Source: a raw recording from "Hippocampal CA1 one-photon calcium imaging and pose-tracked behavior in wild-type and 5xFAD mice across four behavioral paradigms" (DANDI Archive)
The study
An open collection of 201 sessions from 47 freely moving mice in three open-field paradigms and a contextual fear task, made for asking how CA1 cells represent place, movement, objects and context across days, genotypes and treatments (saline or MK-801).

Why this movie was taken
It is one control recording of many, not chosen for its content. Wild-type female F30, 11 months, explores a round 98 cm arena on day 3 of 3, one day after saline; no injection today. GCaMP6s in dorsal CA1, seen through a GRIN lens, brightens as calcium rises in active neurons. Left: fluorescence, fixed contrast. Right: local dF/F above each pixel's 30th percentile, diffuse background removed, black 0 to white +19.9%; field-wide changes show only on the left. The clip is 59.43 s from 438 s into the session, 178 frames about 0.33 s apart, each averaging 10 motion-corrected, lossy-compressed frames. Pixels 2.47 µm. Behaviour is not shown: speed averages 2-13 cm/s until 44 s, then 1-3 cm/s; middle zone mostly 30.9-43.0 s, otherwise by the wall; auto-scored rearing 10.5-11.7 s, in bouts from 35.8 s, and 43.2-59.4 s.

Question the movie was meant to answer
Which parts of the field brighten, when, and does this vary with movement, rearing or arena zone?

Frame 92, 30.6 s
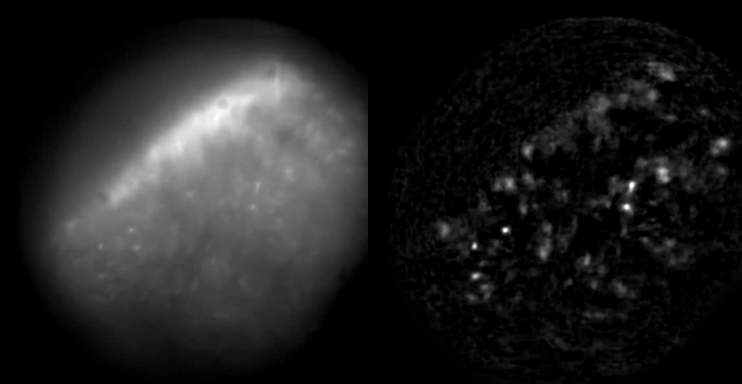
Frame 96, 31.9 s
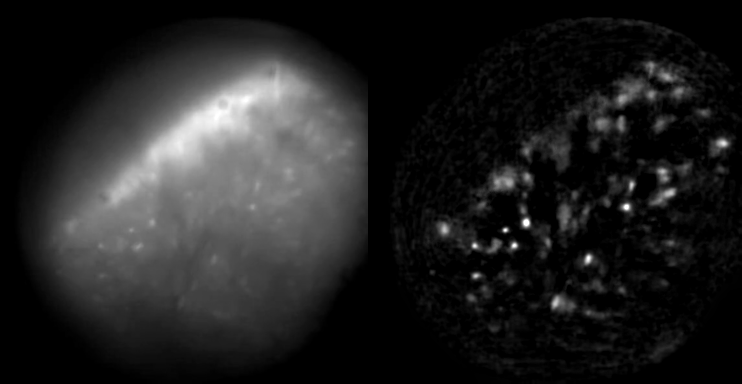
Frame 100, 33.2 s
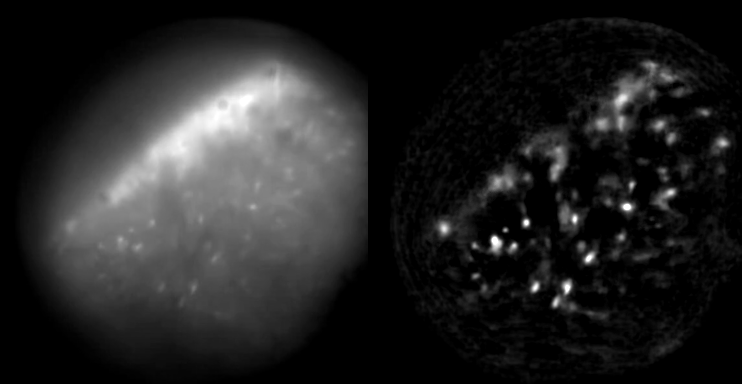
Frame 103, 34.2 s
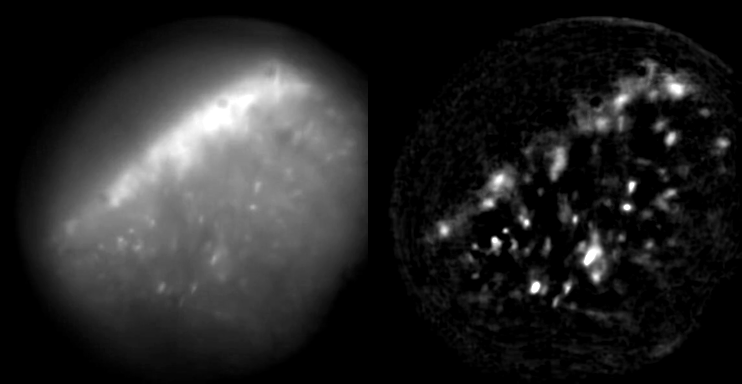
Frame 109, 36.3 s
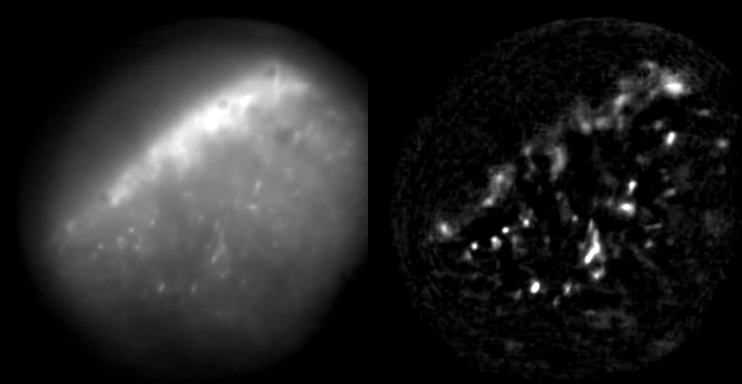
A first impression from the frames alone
Network-wide rise begins before the mouse leaves the wall and subsides before or around its return. Raw fluorescence rises about 21% from 29.5 to 35.3 s and the clearly brightened area grows more than tenfold by 34.2 s. The rise starts about 1.4 s before scored middle-zone entry at 30.9 s, and brightening is already falling before the rear at 35.8 s. Running speed explains it most simply. The early onset also leaves room for an arousal or departure signal that precedes the zone crossing, with place coding of the middle zone added on top. Blood volume or focus could contribute to the diffuse part.

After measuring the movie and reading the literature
Hippocampus glow rises as a mouse starts running
In one wall exit by one mouse, the imaged part of the hippocampus brightened by about 20% over six seconds as the animal sped up, which fits the familiar but loose link between movement and hippocampal activity; a separate 'about to leave' signal is not shown.

First, what could not be tested: whether activity rises before departure at matched speed. There is one clean exit, speed comes in 2-s means, and there is no reference channel.

The brightening is real. As the mouse set off from the wall, mean CA1 fluorescence climbed from +0.6% at 29.55 s to +20.9% at 35.26 s, the largest such rise in the clip. It began 1.0-1.35 s before the scored crossing and was falling before the rear at 35.8 s, though it stayed 8-9% up until the mouse stopped near 44 s. Every pixel rose, and 15.6 of 16.7 grey levels were smooth background. Of 139 cell sites 36 rose and 31 fell against their surroundings: many cells changed, but the net gain is ordinary for this clip. The tenfold area claim varies from 4.8 to 11.6 fold with threshold.

Movement is the likeliest driver, at about 60%. Speed went from 3 to 13 cm/s, signal and speed correlate at 0.71, and the sign repeats in 5 of 5 other movies. Across five open-field movies the field rose after 15 of 21 speed-ups and fell after 19 of 24 slow-downs, but only 10 of 21 rises passed 2%. The link is loose.

Several results go against speed alone. Over the first 30 s r is 0.03. Five other speed-ups in this clip gave -4.0 to +2.7%, against +9.7 and +9.3% in the excursion; with the excursion held out, speed underpredicts 31-36 s by 6%; three other movies show rises at low speed. Something besides speed, such as motor arousal, vigour or location, therefore contributes; which one is inference.

That does not make it a departure signal. Before entry the excess is just 0.1-2.0%, the clip's largest misfit is at 13 s by the wall, and at 38-42 s, still in the middle zone, the excess is gone. Wall exits in three other movies raised the field in 2 of 6 cases, none of the 3 slow ones.

Processing: averaging ten frames blurs onset to 0.33 s, and excerpting one minute gives one event; neither creates a 20% raw rise. The right panel's background removal and thresholds exaggerate area. Shifts were within 0.2 px; a 6% sharpness dip leaves a small focus or scatter share. Blood is untested.

Running-related CA1 calcium activity is known (PMC10641898), and 70% of centre cells fire more in the second before centre entry (PMC9744181). Only a field-wide form would be new, and it is unproven here. No source paper was found.

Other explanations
1. Departure/anticipation signal before the crossing: about 10%. For: a third of the rise precedes the line; excursion speed-ups exceed the other five in the clip; anticipatory centre cells are published. Against: 2-s speed already averages 7 cm/s in 30-32 s, a mouse moves before reaching a line, pre-entry excess is 0.1-2.0%, 1 event, 0 of 3 slow exits. The needed frame-rate, speed-matched test cannot be run here.
2. Zone-related addition (place, novelty or arousal in the middle zone) to the rise: about 25% as a contributor. For: +6% held-out excess at 31-36 s; 22 of 36 rising sites stay below 70% of that height outside 29.5-44 s. Against: excess is +0.5 to -3.9% at 38-42 s while still in the zone; one visit cannot separate place from time.
3. Focus or light-scatter change: about 10% as main cause. For: diffuse, sharpness dips 6% at the peak. Against: shifts <=0.2 px, cells brighten in place, sharpness was already high at 29-31 s while intensity rose.
4. Blood volume or autofluorescence: about 10% as main cause, plausible contributor. For: diffuse. Against: more blood normally dims by a few percent (established knowledge). No reference channel.
5. Display/compression: exaggerates the area count but raw intensity rises independently; under 3%.

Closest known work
PMC9744181 (opened), nearest: one-photon dorsal CA1, open field; most cells sensitive to mobility and/or centre; 69.84% of centre cells (65% in WT) more active in the 1 s before centre entry, typically falling afterwards. Same: region, zone entry, pre-entry rise, later decay. Differs: single cells, many entries, novel bright arena; here one entry, day 3, mostly diffuse fluorescence. Left as new: only the field-wide form of it, unproven.
PMC10641898 (opened): CA1 population event rate rises from resting to running; head-fixed, no zones.
PMC11069053 (opened): GCaMP6s dCA1, many cells synchronised with locomotion in controls; head-fixed.
PMC8775446 (opened): CA1 in free exploration; no field-wide signal in passages read.
PMC6989659 (abstract only): speed representation in rat hippocampus.
PMC6338468 (abstract only): field-wide neuropil signal preceding somata in striatal cholinergic cells.

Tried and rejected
Motion and bleaching as causes. Zone term (1% of variance). Consistent wall-exit effect in F37, F05, F08 (2 of 6). 'All cells join' (36 up, 31 down of 139; net gain ordinary). Pure speed: rejected as sufficient. A common spatial pattern of rises: map correlations with the other three were only 0.15-0.45 (first attempt in a check gave NaN), so this event does not simply repeat the others.

